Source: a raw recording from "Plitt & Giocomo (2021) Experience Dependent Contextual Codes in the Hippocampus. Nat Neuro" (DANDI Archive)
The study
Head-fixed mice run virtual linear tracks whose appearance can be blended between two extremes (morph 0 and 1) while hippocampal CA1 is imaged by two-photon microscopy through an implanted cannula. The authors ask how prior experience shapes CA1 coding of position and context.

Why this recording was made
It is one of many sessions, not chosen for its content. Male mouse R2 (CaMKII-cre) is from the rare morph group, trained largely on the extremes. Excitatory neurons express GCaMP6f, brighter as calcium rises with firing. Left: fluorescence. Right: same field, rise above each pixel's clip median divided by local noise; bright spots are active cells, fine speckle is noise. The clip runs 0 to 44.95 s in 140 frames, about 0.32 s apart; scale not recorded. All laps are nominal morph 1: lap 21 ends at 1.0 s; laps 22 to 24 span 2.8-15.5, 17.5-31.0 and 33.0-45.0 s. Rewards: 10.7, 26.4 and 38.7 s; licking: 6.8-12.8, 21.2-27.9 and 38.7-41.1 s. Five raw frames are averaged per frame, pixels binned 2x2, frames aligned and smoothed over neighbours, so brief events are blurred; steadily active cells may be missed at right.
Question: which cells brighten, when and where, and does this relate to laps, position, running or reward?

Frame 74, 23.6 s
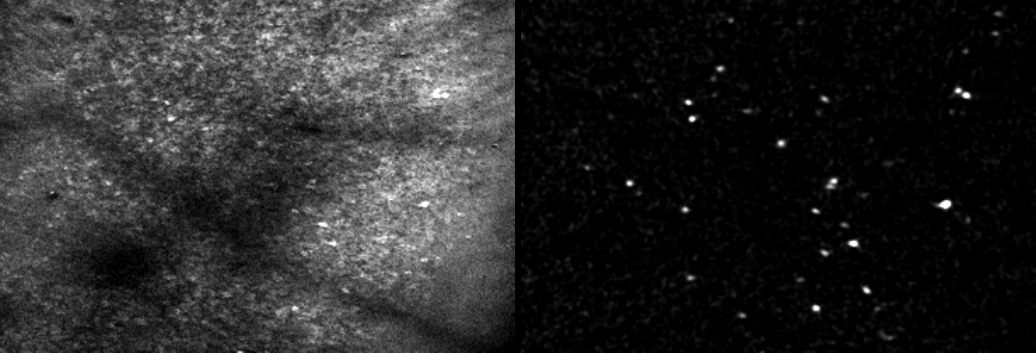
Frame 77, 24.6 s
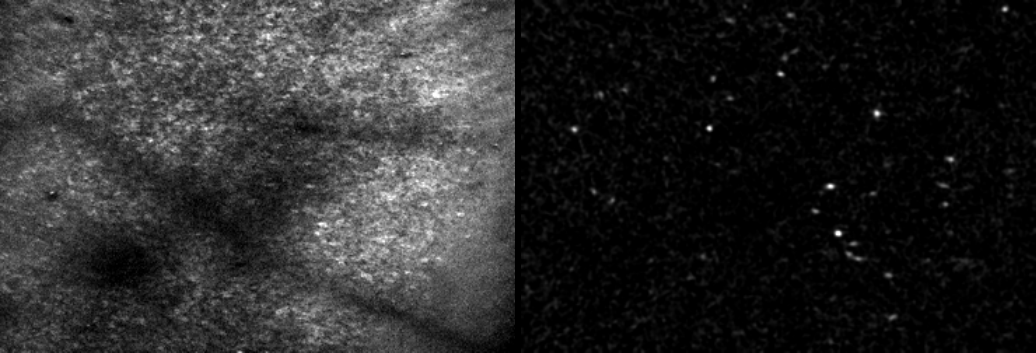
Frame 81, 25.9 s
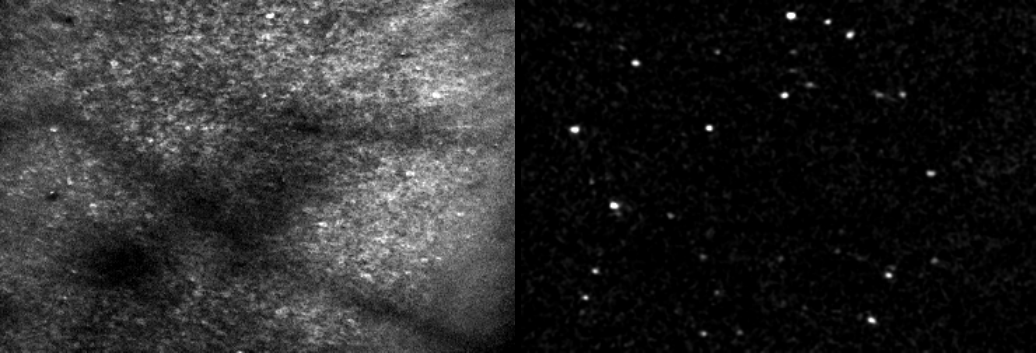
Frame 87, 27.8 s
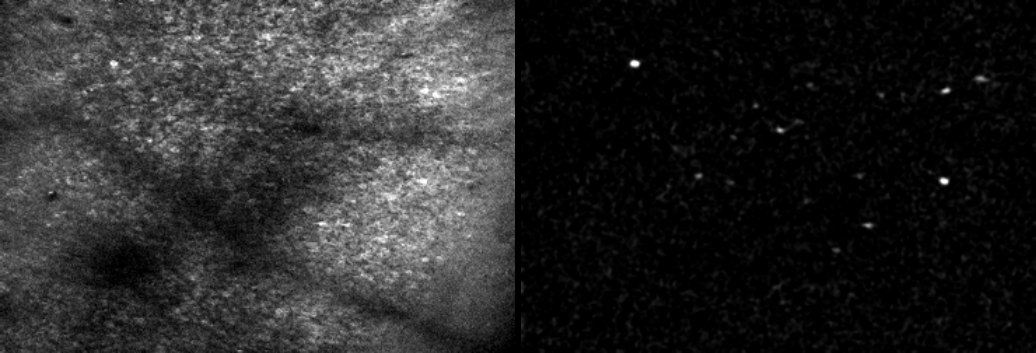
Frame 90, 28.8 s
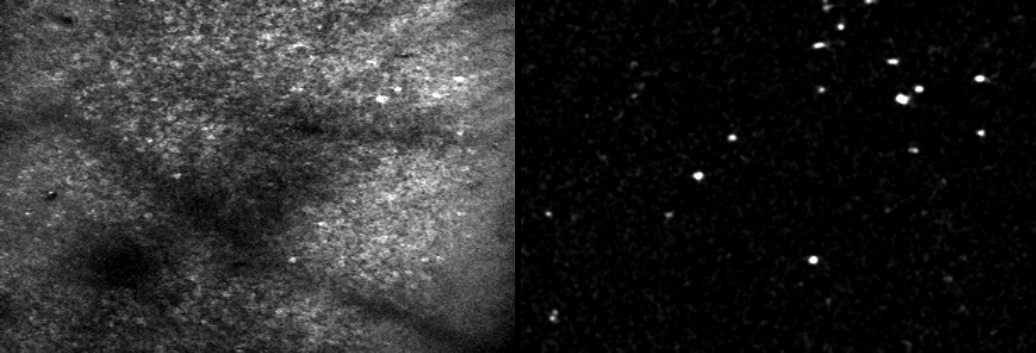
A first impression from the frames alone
Transient replacement of the CA1 map on an unchanged nominal track. Seen: from about 23.3 s mostly new cells join. Usual lap-end cells are absent near 31.0 s and usual gap cells are absent at 31.4-31.7 s. Familiar cells return from 32.0 s, and the lap 24 start set is normal. The background cell pattern does not change. Running and nominal morph do not account for it. The switch begins in mid-lap, not at a boundary. Inference: a second stored map (perhaps the other context of a mouse trained largely on the two extremes), a change in engagement, or a mismatch after licking for about two seconds without reward.

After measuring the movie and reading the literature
Brief whole-population cell swap on a repeated track
Once in this recording, for about two seconds as a mouse ran off the end of a virtual track, nearly all the brain cells usually active then stayed silent (4 of 40 fired) and a different, brighter set fired in turn, before the usual cells returned; the cause is unknown.

What could not be tested comes first. The raw session, the actual morph and scene shown, pupil and axial position are unavailable, so the cause is open. This is one event in one clip.

As the mouse repeats the track, CA1 cells light in a reproducible order that links laps 21-24 and the gaps between them. Gap cells are the most reliable: in its first second, 29 of 33 cells after lap 21 fire again after lap 22.

Late in lap 23 that order fails, but later and for less time than first reported. At 23.0-23.9 s the population still matches lap 24 (r 0.52-0.61). From 24.6 to 28 s, around a late reward, the match is weak, but laps 22 and 24 hardly agree there either (0.19 at 300-400 cm). Lap-end similarity with lap 23 is 0.11-0.20, against 0.39-0.65 among the others. Such weak stretches between same-morph laps also occur in other movies (R1, 0.11 and 0.00; R2 later, 0.00), so this part alone is not remarkable.

The distinctive core is 30.3-32.3 s. Only 4 of 40 early-gap cells from lap 22 fire, a result that holds over five threshold pairs. At 31.0-31.7 s the pattern matches no other moment. Forty-six cells fire in turn and nowhere else before 28 s or after 34.5 s; other windows of this clip have at most 18 such cells, and other movies at most 36. Usual cells return by 33.3 s.

Could processing make this? Averaging five frames and smoothing blur time but cannot invent a two-second set of different cells. Excerpting matters more: cells called unique are unique only to 45 s. Median subtraction can hide steadily active cells, but the usual cells were visible by the same method one gap earlier. Image motion or axial shift is unlikely: silent pixels keep their pattern during the swap and local shifts are small, apart from one dip at 30.4 s like an earlier harmless one. No true axial control exists.

Meaning: gaps after different morphs can differ as much (3/37 in F1), so the change is of context size. Recall of the other context is not shown: the substitutes were rare in a later session's morph 0 laps (6% against 17%), in a test whose late-track control failed. An unseen stimulus or startle remains a strong rival.

The nearest work I opened, PMC9076532, reports CA1 reorganisation on unchanged tracks during disengaged streaks; entorhinal map switching is described in PMC10328512. What is left as new is the brevity, order and self-reversal in a licking, running mouse. The source paper could not be opened.

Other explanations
1. Unrecorded external or VR event, startle or novelty response: about 0.25. For: clip-maximal, bright activity spanning lap end and gap. Against: nothing decisive; running continues. The fluorescence movie does not record the scene or sounds.

2. Ordinary lap variability with a late reward (368 cm, 26.4 s; slowing to 9 cm/s): about 0.15 for the core, and sufficient for most of 24.6-28 s, since laps 22 and 24 agree only 0.19 at 300-400 cm. For: other movies have weak same-morph stretches. Against the core: early gap 29/33 then 4/40; no other 1.3 s window away from the event in this clip has more than 18 clip-unique cells, against 46.

3. Axial shift or motion: about 0.05. For: brief dip to 0.949 at 30.4 s, the lowest in the clip; some streak-like bright structures near the edges. Against: pattern normal at 30.6-32.3 s when the swap peaks, also in the right half; mixing in 20% of another session's image would give 0.948. That is a calibration, not a true axial control.

4. Other-context map: about 0.15, included in the best reading. For: gaps after different morphs differ as much. Against: cells active only at 23.3-32 s are active in the later session's morph 0 laps in 6% (of 72), against 17% (of 228) of ordinary cells. Weak: random locations give 13.6% over that whole clip, ordinary late-track activity showed no cross-session match (p > 0.5), and only one morph 0 lap covers the late track.

5. Disengagement: about 0.05. Licking 21.2-27.9 s, reward taken, normal next lap.

6. Replay or position error within the same map: below 0.05; no clip time matches.

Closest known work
NEAREST OPENED: PMC9076532 (Pettit et al. 2022). Same: CA1 activity shifts to distinct patterns on an unchanging virtual track with a stable field of view. Differs: tied to disengagement, in streaks of laps late in sessions, mainly a degraded code. Left as new: a seconds-long, self-reversing, ordered and brighter substitution in a licking, running mouse, seen once.

PMC10328512, passages opened: describes Low et al. 2021, entorhinal cells switching between aligned maps of an unchanging virtual track, associated with slower running, and cites Sheintuch et al. 2020 for similar hippocampal findings. Same: abrupt switching without cue change; here too the mouse slowed (26-28 s) beforehand. Differs: entorhinal, recurring maps. Low 2021 and Sheintuch 2020 were not opened.

PMC9636178, passages opened: CA1 remaps over laps when reward expectation is lost and partly returns. Differs: multi-lap and unrewarded.

PMC5575492, abstract only: model of brief flickering between two maps after a cue change.

PMC5758554, passages opened: remapping review; the passages read describe no seconds-long switch on an unchanged track.

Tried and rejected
Onset at 23.3 s: rejected; 23.0-23.9 s matches lap 24. Whole late lap 23 as a distinct state: not supported, because 300-400 cm is variable on other laps. Axial shift: not supported. Similar vector elsewhere in the clip: none at 31.0-31.7 s. Morph 0 map by cross-session registration: field aligned (r 0.87), weak match for ordinary activity before 23.3 s (p = 0.012), none for the odd window (p = 0.82), but the late-track control failed too. Shifted-position null in a check returned NaN and was replaced by cell permutation. Selection of clip-unique cells: checked with sliding windows.

